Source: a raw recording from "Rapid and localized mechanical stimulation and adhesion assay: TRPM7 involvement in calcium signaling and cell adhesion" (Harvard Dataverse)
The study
The authors vibrate the soft gel beside human umbilical vein endothelial cells (HUVECs) with a glass probe and measure calcium. One series varies the gel coating; the other compares siRNA against the ion channel TRPM7 with non-targeting siRNA.

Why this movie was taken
It is one of many single-field recordings made to compare calcium signals between conditions; this one is in the TRPM7 siRNA group (from the file name; siRNA given 2 days earlier). Cells express the Cameleon calcium FRET sensor on fibronectin-coated 20 kPa polyacrylamide at 37 C. Left: DIC. Right: same field, YPet/ECFP ratio (higher = more calcium), log scale from blue (1.5 or less) through cyan, green and yellow to red (5 or more). Brightness follows sensor fluorescence; colour in dim areas is unreliable. 40x widefield, pixel about 0.4 µm (inferred). 24 frames over 562 s: every 30 s to 120 s, a pause, every 6-9 s from 214 to 275 s, then 292 s and every 30 s. The stimulus (about 207 Hz, brief) falls in the pause between frames 5 and 6; vibration is not filmed and probe position is not logged. Channels are smoothed and background-subtracted; there is no bleach or drift correction.

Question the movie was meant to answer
Does the calcium ratio change after the gel is vibrated, and if so where, when and by how much?

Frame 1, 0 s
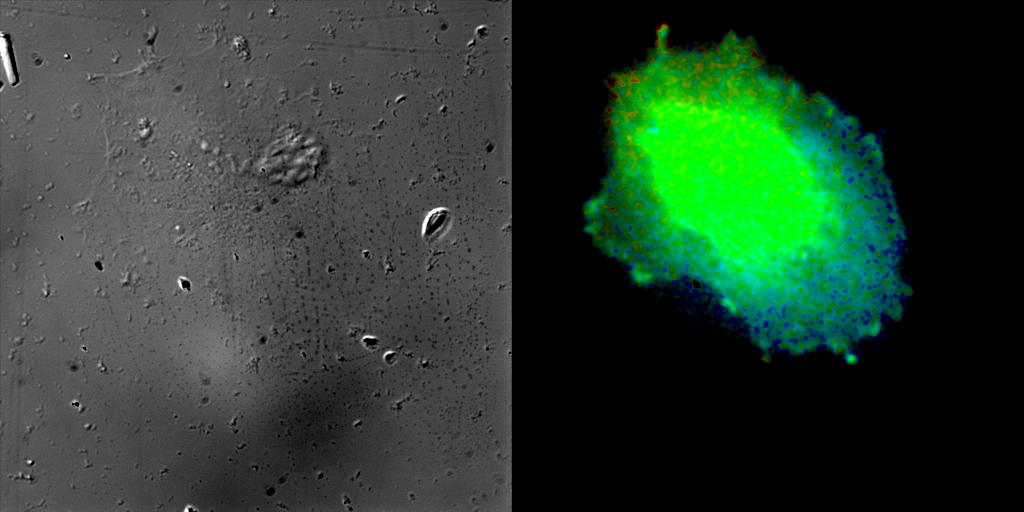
A single endothelial cell is spread thinly over soft, fibronectin-coated gel, gripping it through integrin adhesions that link the matrix to its actin cytoskeleton. Endothelial cells generally hold resting cytosolic calcium near 100 nM by pumping it out across the plasma membrane and into the ER. Force on the adhesions or membrane can open cation channels, and entry or IP3-driven store release then raises calcium within seconds. TRPM7, a calcium- and magnesium-permeable channel fused to a kinase, is one candidate for the entry step. This cell was given siRNA against it, though the movie cannot show how much protein remains. Cameleon reports the outcome: calcium-bound calmodulin folds onto its M13 peptide, bringing ECFP and YPet closer and raising FRET.

Before stimulation, the cell appears to be at rest. Its thick central body, with granular cytoplasm in DIC, holds a nearly uniform mid-scale ratio, roughly 2.5 to 3, with no wave or local hotspot. This is a baseline, not an absolute concentration, and one frame cannot exclude slow oscillation. The thin lamella reads higher along one flank and lower on the opposite one, but it contains little sensor, so background errors or slight channel misalignment probably explain that gradient better than a true calcium difference. Short protrusions at the margin suggest an adherent, intact cell.

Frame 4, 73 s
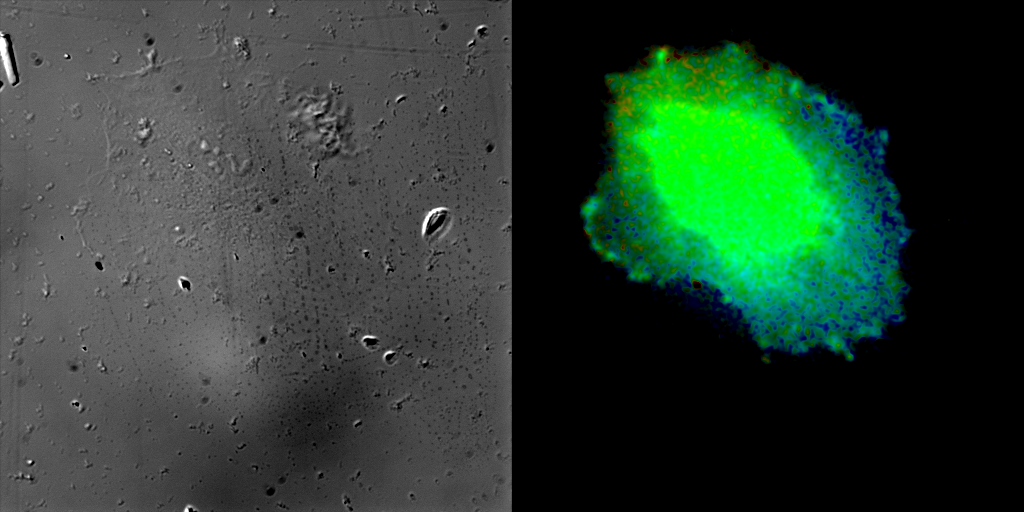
The cell is holding its resting calcium steady: across four frames, about 90 s by the acquisition schedule, the sensor-rich body stays near 2.6 to 2.7, with no wave or spike. Pump extrusion and leak are probably balanced, though an event shorter than the 30 s sampling interval could be missed.

The margin keeps remodelling despite this calm. One finger-like protrusion shortens by about 9 µm, while the lamella along the opposite flank advances by 2 to 3 µm, suggesting local actin and adhesion turnover that needs no whole-cell calcium rise.

In DIC, a wrinkled patch over the cell changes shape and shifts roughly 15 µm toward this advancing flank. It could be a travelling dorsal ruffle, where branched actin folds the upper membrane, but it shows no matching sensor enrichment, so an unlabelled cell or loose material on top is also possible. The nearby thin lamella reads lower as the patch arrives; with so little sensor, added cyan autofluorescence or background error could explain this without a calcium fall.

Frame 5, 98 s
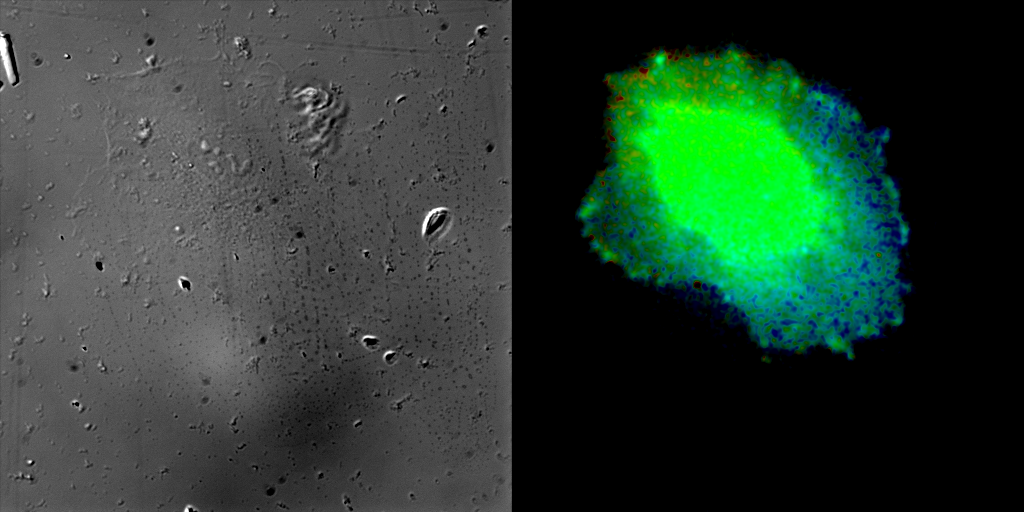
The cell is still at rest in its last pre-stimulus sample, at 120 s by the acquisition schedule: the sensor-rich body reads about 2.6, with no wave or hotspot. Leak and pumping remain balanced, so the movie now has a baseline of 120 s against which to judge the vibration response. The ratio has slipped by only about 2% over that time, probably YPet bleaching. Such stability with TRPM7 targeted does not show that the channel is unnecessary at rest, because the remaining protein is unknown and there is no control cell here.

The wrinkled patch refolds into fewer, bolder ridges but hardly travels. A faint arc now visible beside it in DIC follows the outline of the sensor-filled lamella, so it is this cell's own margin pushing outward, not the spreading edge of a second cell. The reshaping suggests living, actin-driven membrane, perhaps a dorsal ruffle, though an unlabelled fragment on top is not excluded. The lamella beneath still reads low and the sensor body does not respond, which favours a local optical or background effect over a calcium signal.

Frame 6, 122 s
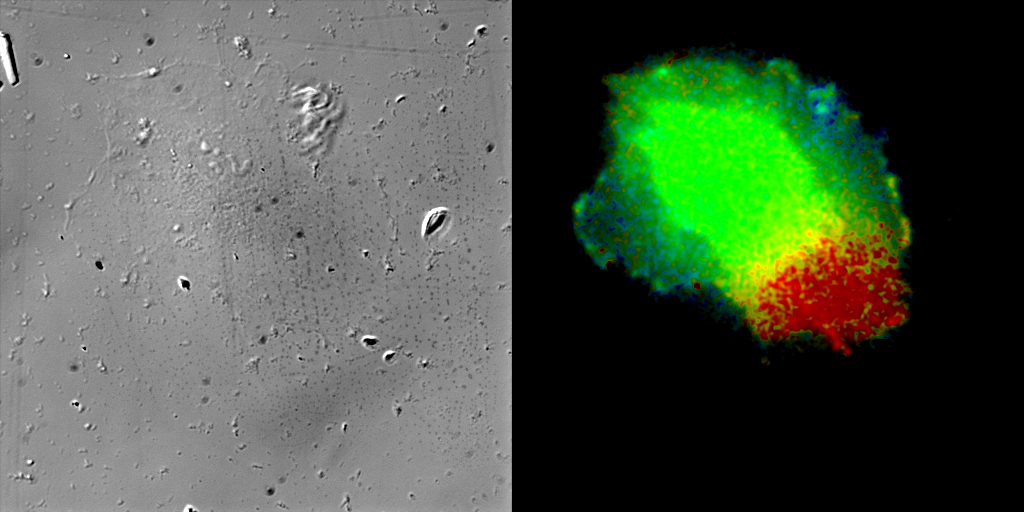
Calcium has surged at one pole of the cell while most of its body stays at rest. This is the first post-stimulus sample, at 214 s by the acquisition schedule. The polar lamella climbs from about 2.1 to the top of the scale (5 or more), grading through the adjacent edge of the sensor-rich body to near-baseline values in the far half. That graded reach into bright cytoplasm argues against background error.

Such a steep gradient probably means local channel entry or store release is outpacing buffering and pumping, or that a wave was caught partway. Membrane injury is also possible. The vibration probably triggered it, and this pole may have been most strained, but the probe position is unknown, onset was unfilmed and a spontaneous event cannot be excluded. TRPM7 siRNA has not abolished responsiveness; residual TRPM7 or other channels could contribute.

The same pole has also pulled in. Its outer margin, steady to within about 2 µm before the stimulus, has drawn back by 4 to 5 µm across the pause, leaving a finger still attached, while other margins hold or advance. Calcium-driven actomyosin contraction would do this; direct displacement or detachment by the probe is an alternative.

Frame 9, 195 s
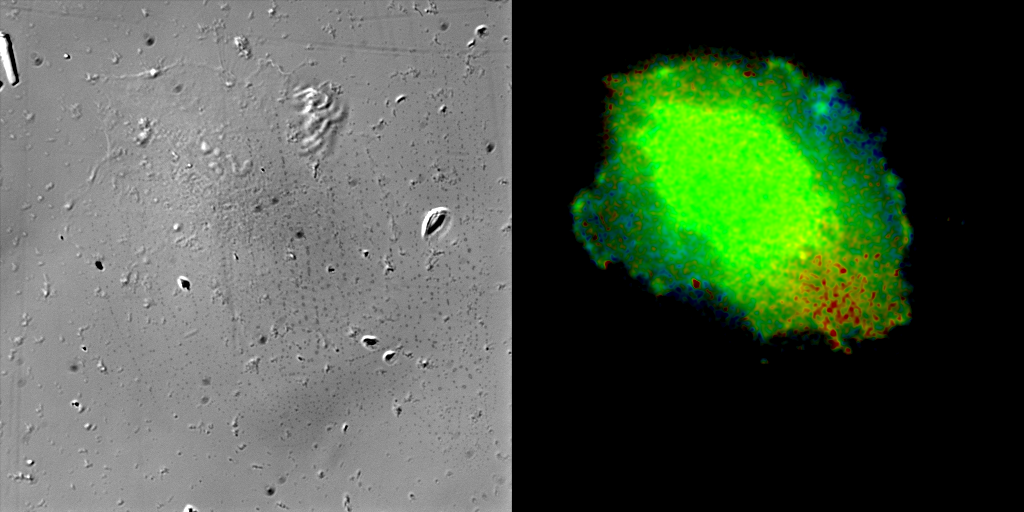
The cell is clearing its polar calcium surge, and the signal has not become a regenerative wave. These frames span 23 s by the acquisition schedule, 214 to 237 s. The pole drops from 5 or more to about 3.4, losing at least half of its excess, most of that in the first 15 s, and then slowing. The high zone shrinks back toward the polar margin, which argues against a wave caught partway.

Entry or release has probably slowed or stopped, letting plasma-membrane and ER pumps, mitochondria and diffusion bring calcium down. The far half of the body, at rest in the first sample, rises by about 7 to 9% as the pole falls, suggesting that some calcium spreads inward and is diluted in thicker, better-buffered cytoplasm. In HUVECs vibrated this way, emptying ER stores or blocking phospholipase C leaves mainly such local responses, while removing external calcium abolishes most (PMC3203865). Local entry with little store amplification would therefore fit here, though the movie does not show the source.

The responding margin retreats another 2 µm or so, close to the ordinary retraction speed of HUVECs, about 6 µm per minute (PMC11378911). Quick recovery argues against lasting membrane rupture, although a small, rapidly resealed tear remains possible. TRPM7's role stays open.

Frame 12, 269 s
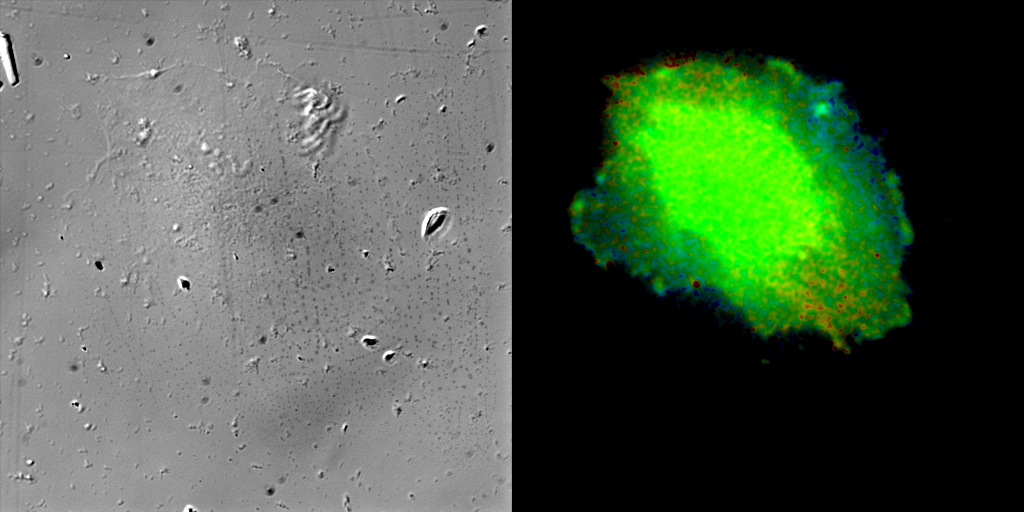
The cell is finishing its local calcium clearance on a slow tail. By the acquisition schedule these frames cover 21 s, ending at 258 s. The pole falls at each step from about 3.4 to 3.0, and the raised edge of the adjoining sensor-rich body fades with it. The pole still reads well above its pre-stimulus level of about 2.1.

The slowing probably reflects pumps working on a shrinking excess while buffers, perhaps mitochondria, return calcium. A small residual influx, or slow unbinding of calcium from the sensor, would look similar. The body holds a plateau near 2.95, roughly 12% above rest, so inward spread has ended or is matched by removal; its rise, arriving after the pole's, is what spread from the pole would give.

The pole's margin now holds about 7 µm inside its pre-stimulus position, with no further clear retraction and no blebbing. The contraction, if that is what it was, has stopped while calcium is still raised, and the margin has not yet re-extended. The wrinkled patch holds its shape, and lasting membrane damage looks less likely.

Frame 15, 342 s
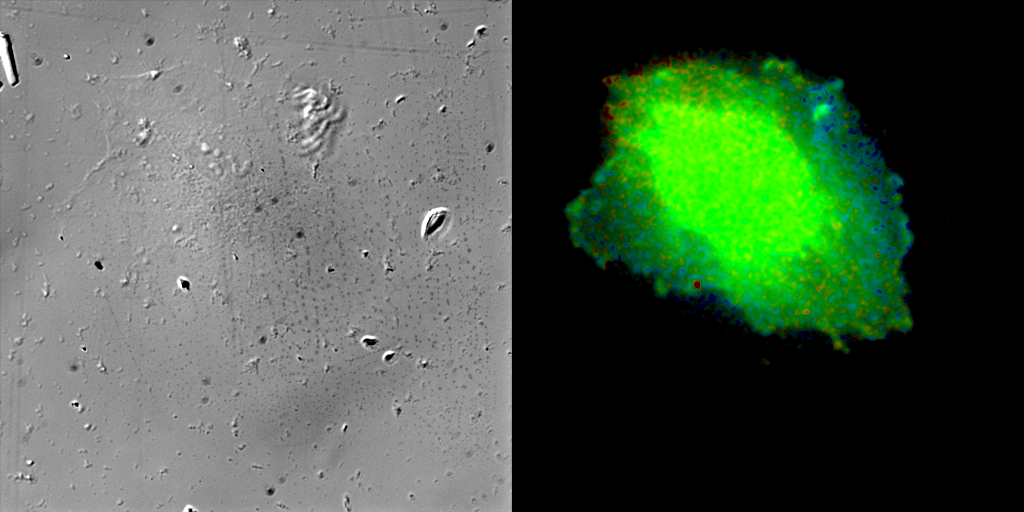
The cell is still restoring calcium at the stimulated pole. By the acquisition schedule, these frames run from 258 to 292 s, so the current frame is 78 s after the first post-stimulus sample. The polar patch fades step by step from about 3.0 to 2.7 and no longer stands out from the adjoining body. Because this pole rests well below the body, at about 2.1, matching it means the pole is still raised by roughly a quarter.

No second pulse or travelling wave appears, so removal now probably exceeds any remaining entry or release. The sensor-rich body eases from about 2.94 to 2.88, fitting removal of the calcium that spread inward, though slow bleaching could account for much of so small a fall. Recovery is strong evidence against a persistent large membrane leak.

On the flank away from this pole, the margin fills a concavity and its DIC edge line lengthens. This is probably local actin-driven protrusion, and pre-stimulus remodelling means it need not be a response to vibration.

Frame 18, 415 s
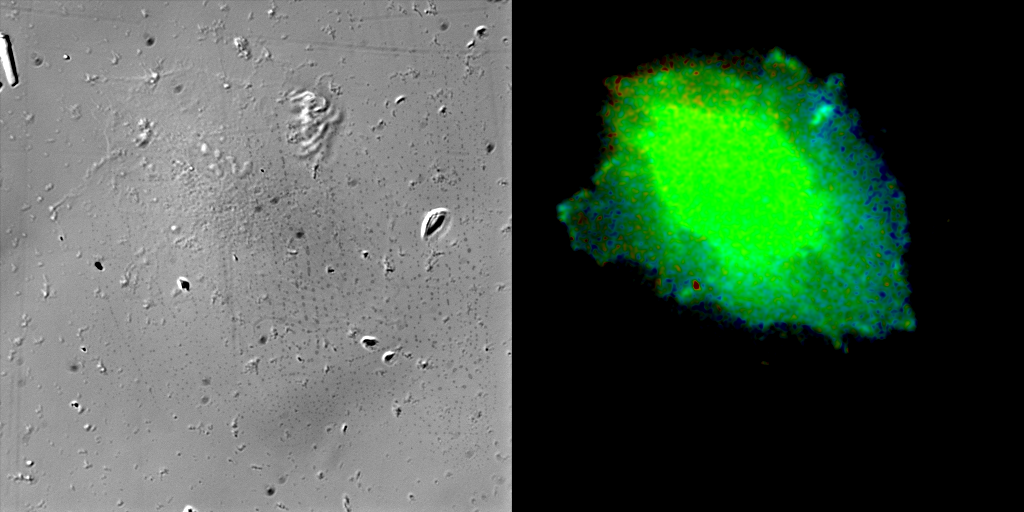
The cell has cleared most of the calcium at its stimulated pole but is not quite at rest. By the acquisition schedule this interval runs from 292 to 382 s. The polar lamella falls mainly in the first 30 s, from about 2.7 to 2.45, then drifts to 2.35; some 90% of the visible excess has gone within about three minutes. The sensor-rich body eases to 2.75, still about 5% above its level before stimulation. Pumps have probably removed the excess, but the cell-wide drift could include uncorrected YPet bleaching, so the slow tail is not purely calcium kinetics. No second pulse appears, so any entry path opened earlier has closed or is matched by extrusion.

On the flank away from this pole, a narrow process lengthens by about 3 µm while the margin beside it draws inward, reopening the concavity filled earlier. A projection beside the wrinkled patch also grows by 2 to 3 µm. This is probably ordinary local actin and adhesion turnover.

A compact, low-ratio bright spot, absent under the wrinkled patch before the pause but present there since, now elongates; folded sensor-containing membrane or autofluorescent material could explain it.

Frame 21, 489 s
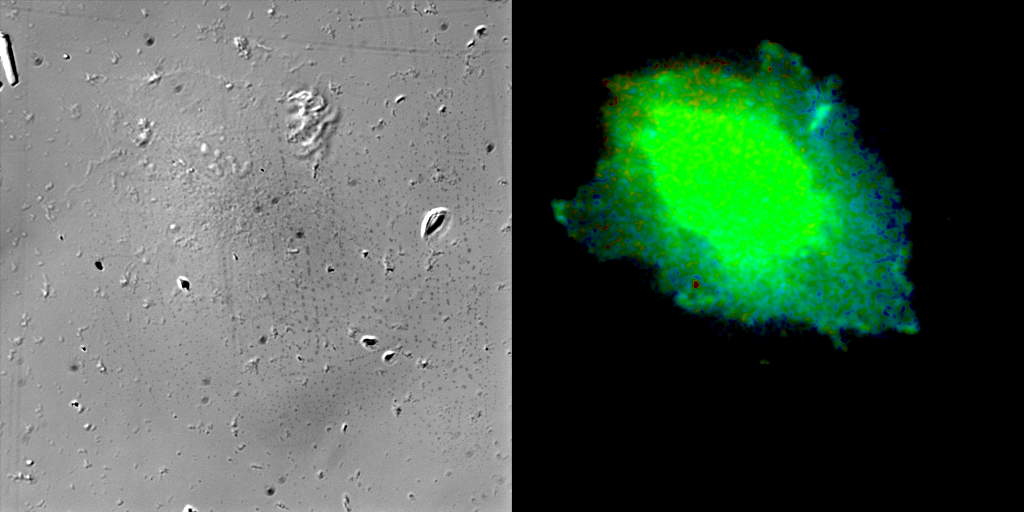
The cell is settling back to rest, and no second calcium pulse follows in this interval, which runs from 382 to 472 s by the acquisition schedule. The stimulated pole now reads about 2.25, close to its pre-stimulus value of about 2.1. Its slight further decline is shared by the sensor-rich body, which drifts from 2.75 to 2.7 after rising little more than a tenth in the surge. The body slipped at a comparable rate before the stimulus, so much of this drift probably reflects YPet bleaching, with slow global pumping removing the rest. Apparently no sustained entry follows the pulse, though brief events could fall between 30 s samples.

The cell keeps exploring its substrate: the narrow process away from the pole and a projection near the wrinkled patch each push out by 2 to 3 µm, probably through actin polymerisation. Similar remodelling occurred before stimulation, so I would not credit the pulse.

The low-ratio bright spot persists as a smoother rod while the nearby ridges refold, so it is a lasting structure, but its identity remains open.

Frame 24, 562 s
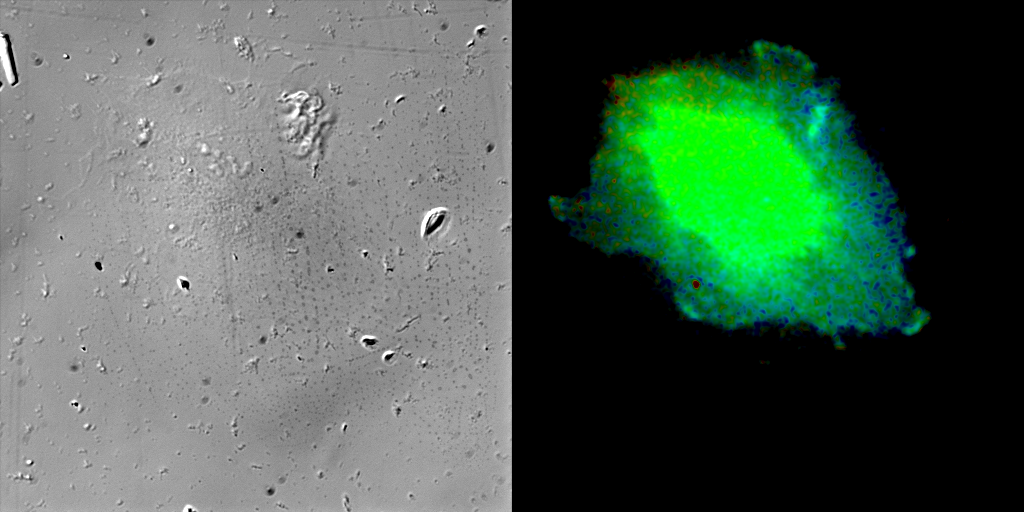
The cell stays at resting calcium to the end of the recording, about 350 s after its first post-stimulus sample. The sensor-rich body reads about 2.6, its pre-stimulus value, and the stimulated pole about 2.2, within some 6% of its own, with no second pulse or wave in the 30 s samples. The single transient therefore left no large sustained rise, and its entry or release path has probably closed.

The margin is more active than the calcium. At the outer corner of the stimulated pole, where it meets the wrinkled patch's flank, the lamella pushes out 4 to 5 µm into a rounded lobe, and a small knob appears along the edge beside it. The stretch of this pole that retracted earlier stays withdrawn, so the pole is extending at its corner and not simply respreading. The protrusion near the patch broadens with a brighter rim. Bright edges at unchanged low ratio suggest thicker, upfolded cytoplasm, probably actin-driven ruffling, without a detectable calcium rise.

The rod thins, then bends or forks as the ridges refold, which favours pliable folded membrane over a rigid inclusion. One cell without a control cannot reveal how much TRPM7 shaped this response.

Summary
An endothelial cell keeps resting calcium low by pumping it out and into stores. Force can open entry channels or trigger store release, and pumps then clear the excess. Times here follow the acquisition schedule, because the evenly spaced labels are misleading. From 0 to 120 s this TRPM7-siRNA cell held an almost flat Cameleon ratio, about 2.6 in the body and 2.1 at the pole that later responded. In the first post-stimulus sample, at 214 s, that pole read 5 or more, grading into a resting far body. At least half of the excess was lost within 23 s. The pole read about 3.0 at 258 s, 2.7 at 292 s, 2.35 at 382 s and 2.2 at 562 s. The body rose only 10 to 15%, its far half peaking about 25 to 40 s after the first sample. No second pulse was sampled. Pumping and diffusion probably account for the recovery. The responding pole's margin drew back about 7 µm between 120 and 237 s and did not return, while other margins kept remodelling and total cell area hardly changed.

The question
Partly answered. Calcium does rise after vibration, at one pole: the ratio goes from about 2.1 to at least 5 (scale maximum), a 2.4-fold or larger change, while the body changes by 10 to 15%. The frames labelled 98 and 122 s bracket it; those labelled 122 to 415 s show about 90% recovery over three minutes. Onset and true peak fall in the unfilmed pause, so latency is unknown. Causation is likely but unproven: five other recordings also show a rise in the first sample after their pause. A blurred DIC shadow beyond this pole could be the out-of-focus probe, but it is there before and after the stimulus, so that is a guess. Dim cytoplasm and uncorrected bleaching limit the late values. One cell cannot show what TRPM7 contributes. The rise evened out across the cell within about 25 s in two non-targeting control cells, but another TRPM7-siRNA cell also responded throughout, and about 20% of untreated HUVECs respond only locally (PMC3203865).

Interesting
1. The large pulse stayed local. In vibrated HUVECs, removing external calcium abolishes most responses, and store depletion or phospholipase C block leaves mainly local ones (PMC3203865), so entry at strained membrane without store amplification could explain this cell. I am confident in the confinement from 214 s onward, but not in the cause. Calcium-free medium, store depletion and bead-based strain maps with a logged probe position would separate entry, release and strain.

2. The responding pole retracted, then grew a rounded lobe at its corner from about 440 s, while a process at the opposite side also lengthened. Local calcium may have driven myosin contraction and later primed Rac-driven protrusion. One non-targeting control cell also drew back about 5 µm at its responding margin, but probe displacement or ordinary turnover remain possible. I am confident in the retraction, not in its cause. Sham probe placement, BAPTA loading, a myosin inhibitor and a Rac sensor would test this.

3. The wrinkled patch moved and refolded before the stimulus, and a low-ratio rod later lay within it, then bent or forked. The arc beside it is the cell's own margin. The patch could be a dorsal ruffle, or a cell fragment on top. Its motion is clear; its identity is uncertain. A membrane dye, F-actin imaging and z-stacks would help.

